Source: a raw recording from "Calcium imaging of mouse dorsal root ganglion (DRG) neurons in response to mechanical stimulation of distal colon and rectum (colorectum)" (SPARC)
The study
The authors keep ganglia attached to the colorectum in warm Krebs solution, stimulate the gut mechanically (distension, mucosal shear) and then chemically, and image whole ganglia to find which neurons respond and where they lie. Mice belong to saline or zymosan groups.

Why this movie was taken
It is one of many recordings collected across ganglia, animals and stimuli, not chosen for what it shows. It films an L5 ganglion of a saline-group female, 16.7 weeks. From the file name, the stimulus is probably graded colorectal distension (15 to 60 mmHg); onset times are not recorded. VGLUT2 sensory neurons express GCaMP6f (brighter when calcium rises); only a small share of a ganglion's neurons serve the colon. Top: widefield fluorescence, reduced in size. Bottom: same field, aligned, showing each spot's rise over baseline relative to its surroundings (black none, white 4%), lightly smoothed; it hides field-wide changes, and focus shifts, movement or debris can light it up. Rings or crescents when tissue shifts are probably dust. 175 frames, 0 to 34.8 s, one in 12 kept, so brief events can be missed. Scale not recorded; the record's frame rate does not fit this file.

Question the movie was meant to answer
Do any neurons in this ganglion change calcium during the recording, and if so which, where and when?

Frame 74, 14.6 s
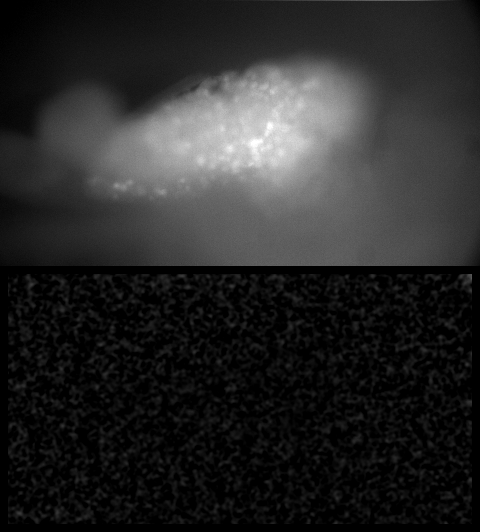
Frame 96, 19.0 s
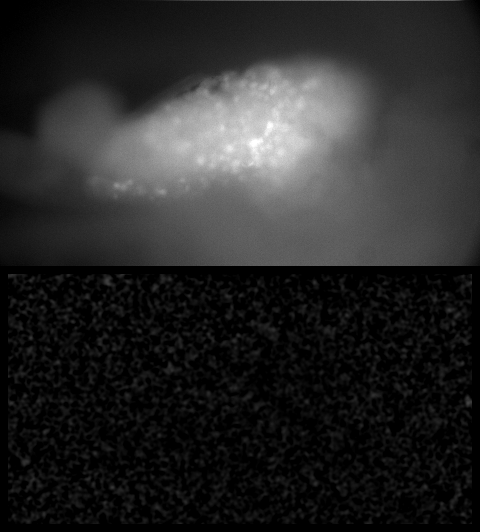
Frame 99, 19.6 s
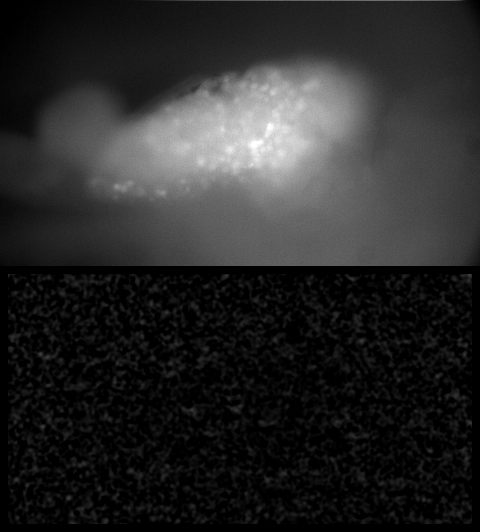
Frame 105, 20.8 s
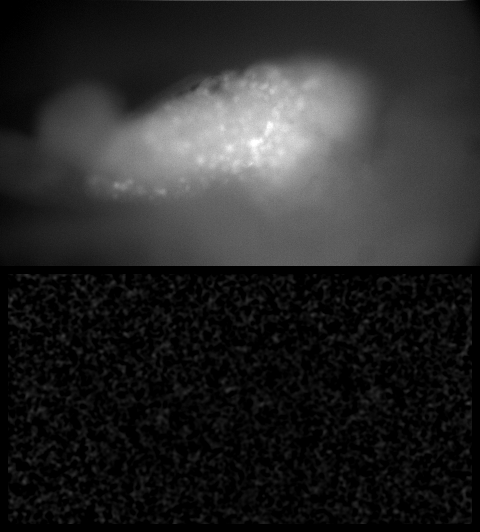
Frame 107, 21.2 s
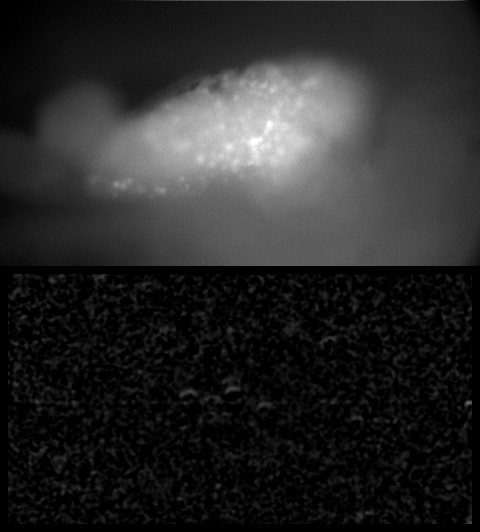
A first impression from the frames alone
A blurred cell that rises in pulls two, three and four but not one, as a high-threshold gut afferent would. Seen: a compact, ragged patch is absent at 14.6 s and clear at 14.8, 15.8 and 16.8 s. It is nearly lost by 17.8 s although the tissue is still displaced. It returns faintly at 21.2-23.8 s and again at 27.8-28.8 s. It is not visible in the sampled frames of the first pull. By the earlier notes it keeps its place within the tissue while the dust arcs shift relative to it. Established: colonic afferents in L5 are rare, and high-threshold ones are expected. Inference: somatic calcium entry from an adapting afferent whose threshold lies between the first two steps. Main doubt: the site sits on the bright tissue edge, where a focus change locked to the pull could also brighten it.

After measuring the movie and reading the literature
A hidden cell answers mainly stronger gut stretches
One blurred spot at the edge of a mouse sensory ganglion brightens by about 1% during the second, third and fourth of four tissue displacements, presumed gut stretches, and at most about a third as much during the first, which looks like one out-of-focus nerve cell that answers mainly strong stretching.

A mouse's fifth lumbar ganglion holds very few neurons that serve the colon. The first reader noticed one blurred patch on its upper edge that brightened in three of four tissue displacements, and feared that the bright edge had moved in and out of focus.

First, what is missing: no pressure trace, one rising series, no calcium-insensitive channel, no tracer, no repeat. And one result against: the first step is not cleanly silent.

The four holds last about 4.5 s with rising displacement, fitting the published 15, 30, 45 and 60 mmHg protocol. In my own alignment of the raw panel the patch rises 0.90, 0.71 and 0.79% in steps two to four; none of 20 control sites on the same margin exceeds 0.24%. Step one gives 0.10-0.28%, 11-32% of step two, inside the range of the controls.

Movement explains it poorly. The patch stays with the tissue in y, and its size does not grow with displacement. In steps two and four it peaks 1.2-1.4 s after a jump finished in about one frame and fades about a second before release. Step three hardly fades. When local shift, defocus and gain are fitted, a cell-sized disk is still needed in all three steps, and 0 of 16 edge controls match it. Motion and focus do explain 61% of the trace, since both follow the holds; adapting responses explain 76%. A deep structure creeping into focus just here remains possible.

Processing is an unlikely source: the patch is in the raw panel before any display mapping. Size reduction and defocus dilute it, and one frame in 12 hides single-spike detail. I averaged frames within holds, but controls were averaged the same way. I chose the site from step two; in step four's fading map the strongest spot again lies within 2 px of it.

The best reading is one defocused neuron whose calcium rises during stronger distension, probably a high-threshold muscular afferent. In the shear recording of this ganglion the site is silent, which fits, weakly, as no certain shear responder was found. One other distension movie (L6) could have shown such a patch and did not; the other (L1) is too noisy to tell.

This is not new biology. The laboratory defined the class by response to 30, 45 and 60 but not 15 mmHg, and found seven L5 colorectal afferents among 791, all seven of this class. This is probably one more. Its 1% signal lies below their 3% criterion, so such cells could be missed at ganglion edges; one case cannot say how often.

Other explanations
They overlap and need not sum to 1.
1. Movement or defocus at a bright edge, about 10%. For: locked to the holds; motion and focus alone explain 61%; tissue creeps during holds. Against: 0 of 20 edge controls do it; size does not grow with displacement; the patch remains after local shift, defocus and gain are fitted, 0 of 16 controls matching; residual misalignment unchanged at 0.06 px. A deep structure creeping into focus just here is not excluded.
2. Dust on the optics, about 2%. For: many arcs nearby; x position cannot separate. Against: in y it stays with the tissue; no arc shape.
3. Lower-threshold afferent with a weak step 1 response, about 20%. For: 0.10-0.28% in step 1. Against: edge controls reach 0.22%, and it is at most about a third of step 2.
4. Pull on the ganglion or nerve rather than gut pressure, about 10%. For: every hold displaces the ganglion, step 1 least. Against: size does not follow displacement. Not separable here.
5. Two overlapping cells, about 5%: centroids agree within about 1-2 px error, so not needed.
6. Spontaneous firing, about 1%: rises begin within about a second of 3 steps, none in the 14 s before.

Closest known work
PMC6513768 (opened in part), the nearest: 791 colorectal afferents in L5-S1 by the same kind of preparation; only 7 (0.9%) were in L5 and all 7 were HT muscular. Same: segment, genotype, stimulus steps, proposed class. Left as new: one further probable case, dim, out of focus and fading within two holds.
PMC7991386 (opened in part): same class definition; 3% detection criterion, so this cell would probably be missed.
PMC5106201 (not opened, search entry only): GCaMP imaging of somatosensory DRG neurons in vivo; different target.

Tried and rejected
A spot at y=150, x=195 in the shear movie looked like a responder, but a step-locked site lies at almost the same camera pixel (151, 195) in another mouse's L6 movie, so I treat it as probably an optics flaw, not a positive control. Strongest L6 change (127, 365) is dips, not locked to the steps; other L6 sites step with the holds and mostly stay flat, as motion would. In the L1 movie the edge site at 108, 208 follows displacement; the L1 fading map has spots of 0.56 and 0.53, no larger than expected of that noisy movie and not followed up, so no negative is claimed there. First L6/L1 maps were spoiled by image borders. A simple tissue-against-camera test of the step 4 fade was weak (0.55 against 0.40%), because the patch is broad; the centroid in y carries that point. An earlier statement that step 1 is at most a fifth of step 2 was too strong and is now a third.

